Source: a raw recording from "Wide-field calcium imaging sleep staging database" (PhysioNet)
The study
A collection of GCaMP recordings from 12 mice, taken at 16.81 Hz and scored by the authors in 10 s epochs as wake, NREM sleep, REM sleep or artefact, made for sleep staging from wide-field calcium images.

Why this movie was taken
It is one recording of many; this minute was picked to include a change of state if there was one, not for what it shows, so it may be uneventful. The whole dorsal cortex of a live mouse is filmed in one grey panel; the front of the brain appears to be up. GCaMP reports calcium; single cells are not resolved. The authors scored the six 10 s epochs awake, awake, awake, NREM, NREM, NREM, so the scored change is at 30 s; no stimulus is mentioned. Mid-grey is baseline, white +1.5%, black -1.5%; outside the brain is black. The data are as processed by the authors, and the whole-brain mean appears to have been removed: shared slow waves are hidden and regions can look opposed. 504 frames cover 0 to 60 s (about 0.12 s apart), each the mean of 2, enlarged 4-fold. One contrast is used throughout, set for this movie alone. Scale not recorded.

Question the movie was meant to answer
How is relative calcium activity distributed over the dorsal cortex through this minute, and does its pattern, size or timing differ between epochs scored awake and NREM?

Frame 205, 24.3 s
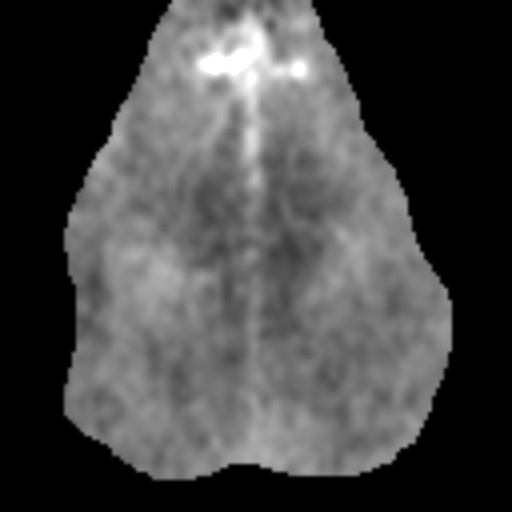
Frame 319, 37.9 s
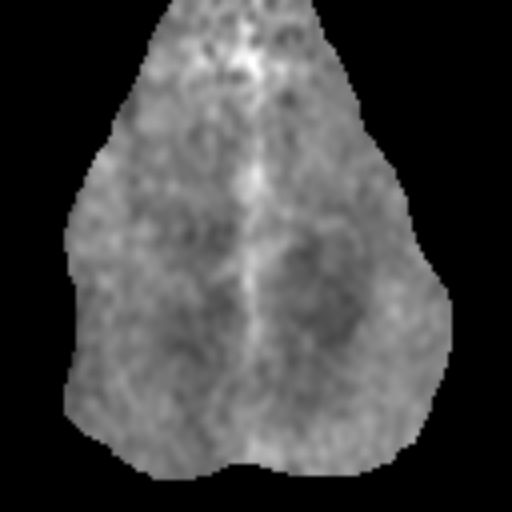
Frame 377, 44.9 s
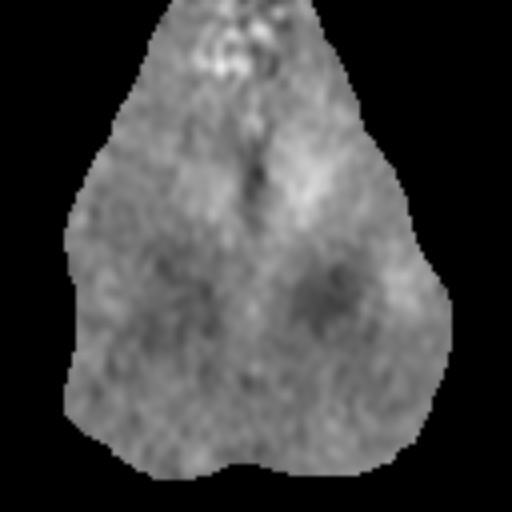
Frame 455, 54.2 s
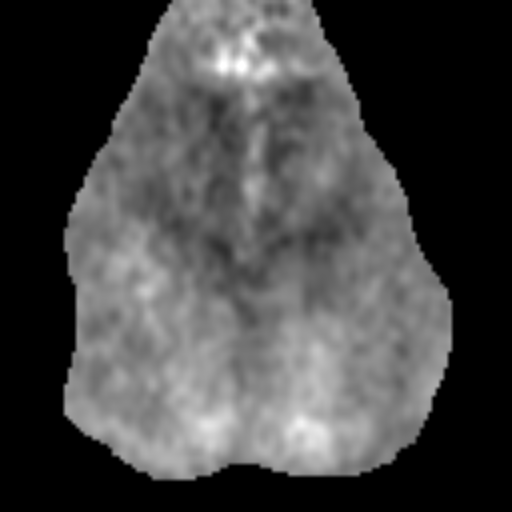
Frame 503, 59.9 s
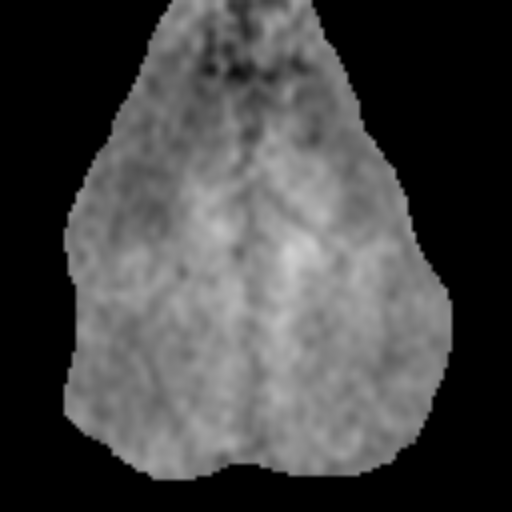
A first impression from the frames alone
The relative low moves forward after the NREM scoring: visual/retrosplenial in wake, a compact parietal site in NREM. In wake epochs, lows sit mainly in medial visual and retrosplenial cortex and are diffuse (2.9, 3.3, 6.0, 8.5, 15.4, 18.7, 25.6 s). From about 38 s they return as a compact, clearly bounded oval in parietal/medial somatosensory cortex at almost the same place (37.9, 42.7, 44.9, 54.6 s), with a weaker partner in the other hemisphere. The notes compare states by power and front-back opposition, not by where the low falls. Repeated local silent periods at one preferred site could produce this, since NREM slow waves can be local (established in other work). The low at 32.4 s is broad and intermediate. Because the brain mean is removed, the site may only be rising less than its neighbours.

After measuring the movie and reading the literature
Visual–parietal balance tilts with sleep in one mouse
In three recordings of one mouse, the dimmest spot in the back half of the right cortex moves from visual cortex when awake to parietal cortex in non-REM sleep, mainly because the slow background level of the two areas shifts, while brief parietal dips occur in both states; two other mice did not show it.

Limits first. The effect is counted in one mouse. Two other mice did not show it, a fourth recording of the same mouse shows reversed NREM levels, and neither electrical activity nor blood absorption nor the unsubtracted brain mean can be examined.

The reader saw the darkest patch of posterior cortex move forward when mouse Ms6 was scored asleep, and suggested that a preferred parietal site falls silent repeatedly. The movement is there. In the main movie the deepest right posterior pixel is visual in 82% of qualifying wake frames and parietal in 85% of qualifying NREM frames. Over three recordings, parietal lows rise from 51 of 308 wake frames to 153 of 269 NREM frames. The claim that the sleep patch is more compact is only a tendency (p=0.09).

The silent-period reading is not supported. When each 10 s epoch's own mean is subtracted, low frames are parietal in 56% of cases in both states, and the site dips 16 times in wake and 19 in NREM. Clear parietal ovals occur in epochs scored awake (fc8 frames 262 and 446). What changes is the slow background: right parietal minus visual level is positive in 9 of 9 wake epochs and at or below +0.03 in 9 of 9 NREM epochs (8 negative), in forward, alternating and reversed state order. Regions set on the main movie separate the states in the other two at the smallest attainable p (0.005). Highs move the opposite way, as a background shift predicts. The background does not explain everything: with every frame counted, a shift of about 3 rows out of 15 survives epoch-mean subtraction (p=0.012), and the main movie alone has 7 local dips in NREM against 3 in wake. A minor true change in fast events remains possible.

Processing could shape the picture. Per-frame mean subtraction cannot alter a difference between two regions, and regressing out the sinus trace leaves the result; pixel-wise regression could. The movie's two-frame averaging is the same in both states. The one-minute excerpt matters: levels depend on the recording's own baseline, and in fc7 NREM visual cortex is far below baseline before REM.

The nearest paper opened, PMC9653484, reports state-dependent regional levels with a visual/retrosplenial component strongest in REM and higher somatosensory activity in NREM. What remains new is a wake-to-NREM visual-parietal tilt in one mouse. Its cause, neural or vascular, is untested. The decisive test is atlas-aligned state levels and dip rates in all 12 mice with the mean kept and blood absorption corrected.

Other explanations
1. Repeated NREM-specific local silent periods at a parietal site. For: raw dips 17 against 4; clear ovals in fc8 frames 36 and 143; the residual shift above. Against: local dips do not differ by state at any of 3 thresholds (p=0.52-1.0 with the 10 s median removed); clear parietal ovals in wake (fc8 frames 262 and 446). About 15%. The decisive test, electrical recording, cannot be run.
2. Mean removal. Subtracting one value per frame cannot change the parietal-visual difference, and regressing out the sinus trace (a possible mirror of the mean) leaves it (-0.49, p=0.00025). But pixel-wise regression by the authors could alter it, and whether parietal truly falls or visual rises is unknowable here. Sinus sign at parietal dips is mixed.
3. Drift, bleaching or hardware. Against: the sign follows state in forward, alternating and reversed order. About 5%.
4. Blood-volume residue, or eye opening, locked to vigilance. For: bright and dark sinus and branch vessels; large NREM blood-volume rise reported (PMC7758068, abstract only). Untestable here. About 35-40% as an important contributor.
5. A wake-to-REM gradient rather than NREM itself. fc7 right-left average slides from +0.53 to -0.61 into REM. But its NREM values (+0.53, +0.70, +0.09) resemble Ms6 wake, so the level depends on recording baseline.

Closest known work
PMC9653484 (opened), the nearest: cortex-wide calcium in mouse wake, NREM and REM, global signal regressed out. Same: relative regional activity depends on state; a visual/retrosplenial component is separate from a somatosensory one; activity comes as brief events of about 0.9 s. Different: its visual/retrosplenial component is stronger in REM and lower in both wake and NREM; somatosensory activity is higher in NREM; NREM is fairly uniform with retrosplenial least. Left as new: a visual rise and parietal fall from wake to NREM, in one mouse. Its Fig. 1e and Supplementary Fig. 4 plot regional state levels by caption and text (not seen).
PMC5648115 (opened in passages): GCaMP, global signal regressed; front-back anticorrelation in delta and parietal connectivity change between ketamine/xylazine and wake. Different: anesthesia and connectivity, not sleep and background level.
PMC11116703 (opened in passages): retrosplenial components prevail in deep isoflurane; no natural sleep.
Not opened: PMC5401891 (slow-wave motifs towards waking), PMC6018150 (local and widespread human slow waves), PMC7758068 (blood volume in NREM).

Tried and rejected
Thresholds -0.35, -0.45, -0.55%, raw and 5 s filtered: raw centroid shift -10 to -11 rows (p=0.02, 0.02, 0.10); filtered shift near zero. A 5 s filter can create false dips beside peaks, so epoch-mean and epoch-median subtraction and 2, 5 and 10 s filters were added; results are mixed as reported. Highs shift backwards in NREM (+12 rows, p=0.002), as a background shift predicts. Whole-map template from main: fc6 p=0.15, fc8 p=0.10 (minimum 0.05 each), Ms4 p=0.73, Ms3 p=0.40, Ms6 fc7 reversed. Half-depth area by state: p=0.09. Left hemisphere: same direction, mean -0.24 against -0.47 on the right, epochs nearer zero. The first draft's p=0.000125 was a float-tolerance error; the value is 0.00025.

